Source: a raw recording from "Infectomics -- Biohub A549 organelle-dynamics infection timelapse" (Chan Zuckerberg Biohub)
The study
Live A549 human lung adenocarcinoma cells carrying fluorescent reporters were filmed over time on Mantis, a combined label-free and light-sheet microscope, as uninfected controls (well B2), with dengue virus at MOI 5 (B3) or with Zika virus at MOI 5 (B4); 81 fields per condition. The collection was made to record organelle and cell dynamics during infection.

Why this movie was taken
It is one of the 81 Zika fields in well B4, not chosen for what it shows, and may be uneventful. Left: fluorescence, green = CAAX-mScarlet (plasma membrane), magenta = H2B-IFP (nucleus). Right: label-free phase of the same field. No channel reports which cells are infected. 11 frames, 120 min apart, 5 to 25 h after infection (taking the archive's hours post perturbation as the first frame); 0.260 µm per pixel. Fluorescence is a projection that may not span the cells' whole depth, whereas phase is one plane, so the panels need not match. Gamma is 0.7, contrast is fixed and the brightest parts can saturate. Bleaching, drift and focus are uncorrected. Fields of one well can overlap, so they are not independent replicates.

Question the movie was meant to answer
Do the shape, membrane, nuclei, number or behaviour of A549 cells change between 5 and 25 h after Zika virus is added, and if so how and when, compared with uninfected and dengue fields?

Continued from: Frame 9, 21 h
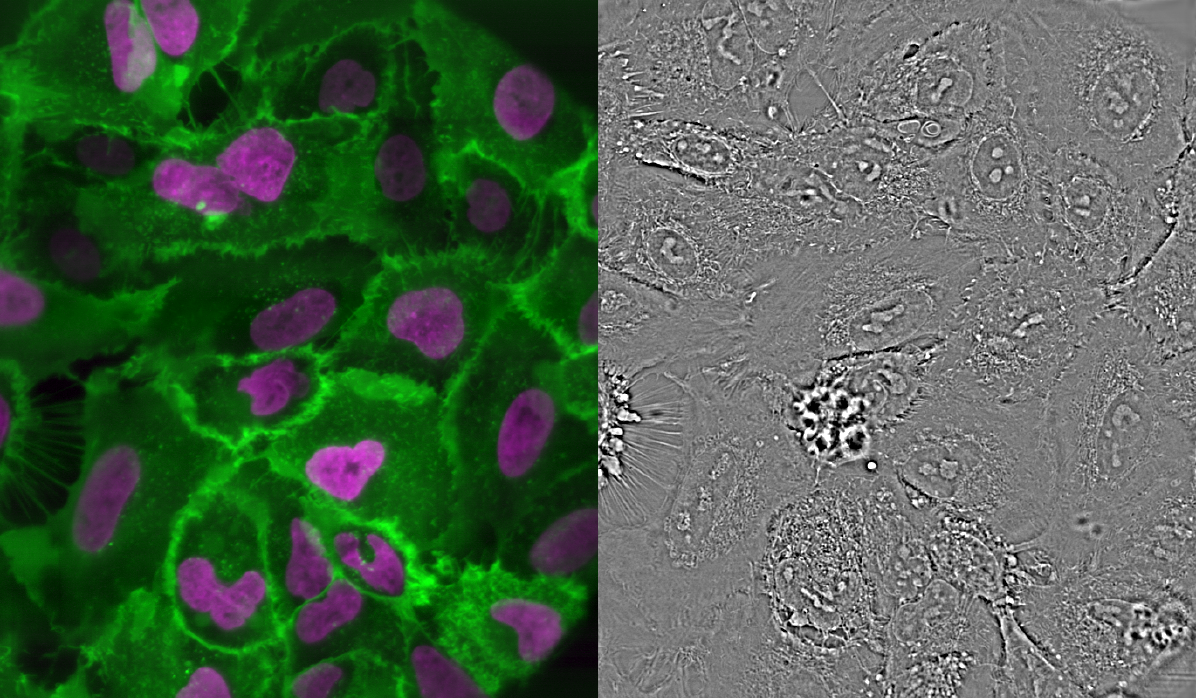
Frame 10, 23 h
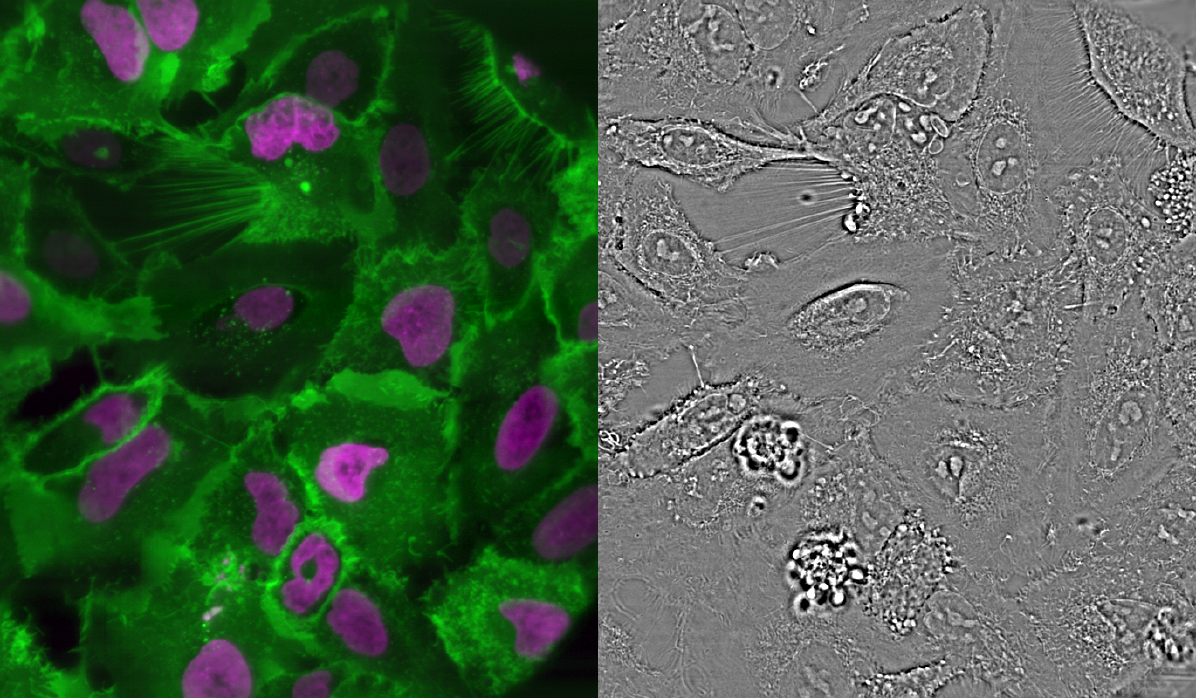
Cell death and contraction are now changing the field. The lower-left cell has probably died by apoptosis: its U-shaped nucleus is gone, small H2B fragments lie in its place, and phase shows refractile blebs there. It went from lobed to U-shaped nucleus, then contraction, then fragments over about six hours. Nuclear deformation preceded death here, but other cells have recovered from it. Zika-induced death is plausible, but infection remains unmarked.

In the upper sheet, a cell has pulled in one side, leaving long retraction fibres. Where the two sister nuclei touched, one coarse, bilobed mass remains, and the large CAAX spots have shifted with it. Its area and H2B match only one of the two, so the other may be outside the projection or lost; a single binucleate cell is possible but not shown. The upper-right cell has also withdrawn, leaving fringing fibres around a small, bright chromatin patch, probably mitotic rounding.

The dim flat cell below has a nucleus reduced from about 245 to 130 µm², a refractile perinuclear rim and gathered puncta, the same change that a brighter neighbour passed through at 15 h. The cell with the cavity now has a ring-shaped nucleus in a granular, contracted body, so its apparent recovery was incomplete.

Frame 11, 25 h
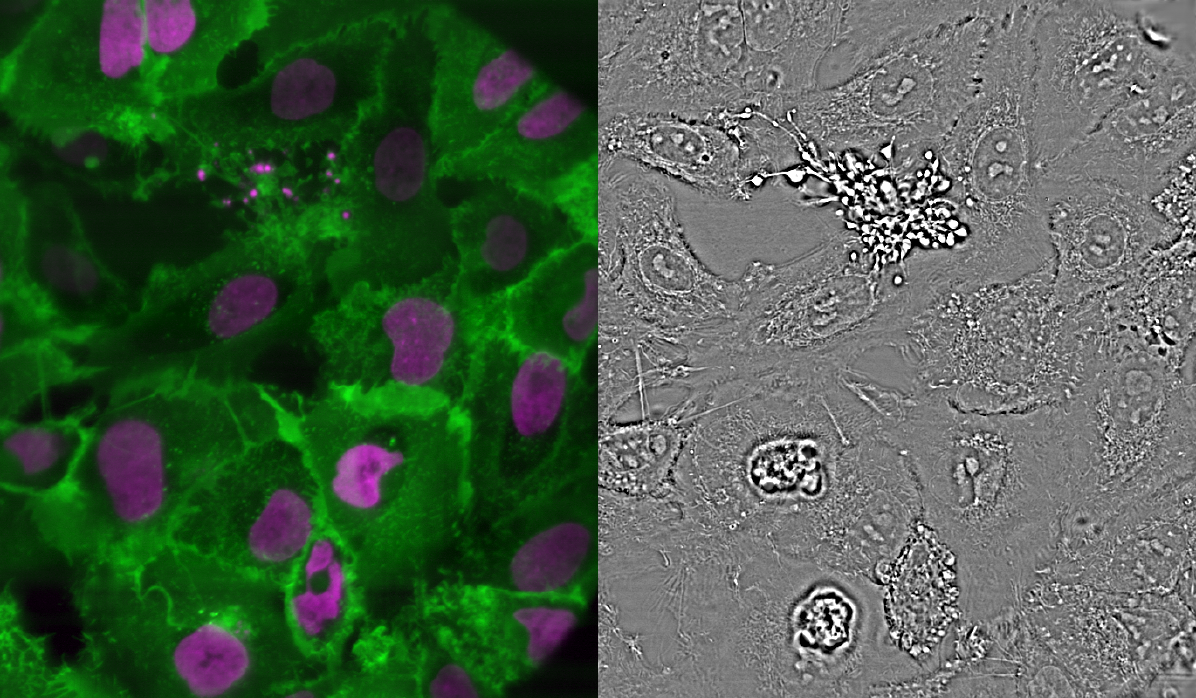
The upper-sheet cell with the bilobed nucleus has died, almost certainly by apoptosis. Its nucleus has broken into scattered, compact H2B beads, and phase shows refractile blebs in its place, with beaded strands where it was tethered to a neighbour. It went from contraction to fragmentation within about two hours, whereas the lower-left cell bent its nucleus for hours first, so prolonged nuclear bending is not a required prelude to death. Its earlier chromatin bridge makes a failed division one possible cause besides Zika.

The upper-right cell has probably divided: two similar nuclei lie where one small, bright chromatin patch was, as expected after mitotic rounding. The dim flat cell below has relaxed, its nucleus back to about 200 µm² with no refractile rim. The brighter flat cell that recovered at 17 h is again notched, with CAAX puncta in the recess. The ring-nucleus cell farther down remains contracted and granular.

Older remains have compacted, perhaps through engulfment by neighbours. Late death thus coexists with division and recovery, and infected cells remain unmarked.

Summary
A549 cells maintain a sheet by spreading, migrating and dividing. From 5 to 15 h they closed an open gap, mainly by migration: cell-free area fell from roughly a fifth of the field at 5 h to a few percent by 11–13 h. Two compact, tethered cells, probably late daughters, separated and spread by 7–9 h. Division probably continued, with a likely metaphase at 7 h and probable new daughters at 7, 13, 21 and 25 h; the left-sheet pair from 7 h shared a chromatin bridge at 11–13 h. Isolated, reversible nuclear indentation began at 13 h in one flat cell and at 15 h in another. At 17–21 h several cells below the old gap contracted and bent their nuclei around granular cytoplasm or CAAX puncta, probably as crowded organelles or contractile forces pressed on them. Outcomes differed: both flat cells recovered a smooth nucleus within two hours, whereas the upper column cell's nucleus went from oval at 17 h to waisted at 19 h and was replaced by blebs at 21 h, and a U-shaped nucleus at 21 h gave way to H2B fragments at 23 h. With the scattered H2B beads at 25 h, this makes about three sites of probable apoptosis. Most other cells stayed spread, with clear nucleoli.

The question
The movie answers this partly. Shape, nuclei and behaviour do change: migration and gap closure dominate at 5–13 h, nuclear deformation and contraction at 15–21 h, and death at 21–25 h. CAAX puncta gather in some nuclear notches, but no general membrane change is evident. Nuclei entering and leaving the view, and fading H2B, prevent a reliable count. The timing suits Zika: in other work its ER compartment bends the nucleus and matures mostly between 12 and 24 h (PMC8699624), and by 24 h most infected A549 cells cluster replication sites on one side of the nucleus (PMC13288479). That clustering is reported to delay death, however, so death by 25 h is not clearly expected. Against three uninfected fields, one dengue field and a second Zika field, gap closure and division are not specific to Zika, and neither are notched or C-shaped nuclei. Late nuclear fragmentation was seen in both Zika fields and at least once with dengue, but not clearly in the uninfected fields at 21–25 h. This hints at virus-linked death, but so few fields cannot establish it, and infected cells are unmarked.

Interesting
First, two different flat cells drew in their nuclei under a refractile rim and relaxed within two hours, one at 15 h and the other at 23 h after an earlier indentation at 13 h. Nuclear area and H2B fell together, so part of the nucleus was probably displaced in depth rather than condensed. An uninfected cell did the same at 19–21 h, so this is probably a general contraction or osmotic response. Imaging every five minutes in 3D with actin and ER reporters, plus myosin inhibition, would test it.

Second, one nucleus wrapped around a puncta-containing cavity from 19 h and was still ring-shaped at 25 h in an intact cell. The cavity may hold endomembranes, viral ER compartments or an engulfed body. An uninfected nucleus curved for hours around a granular body containing H2B, which makes engulfment a serious alternative. NS3 or dsRNA staining with ER and lysosome markers, or correlative electron microscopy, would separate these.

Third, the upper-sheet death at 25 h involved a pair of sister nuclei once joined by a chromatin bridge. They came to touch at 21 h, but the bilobed mass at 23 h held only about one nucleus's H2B, so fusion into one binucleate cell is unproven. A segregation error could have caused this death without Zika. Faster 3D imaging with p53 and caspase reporters would distinguish them.

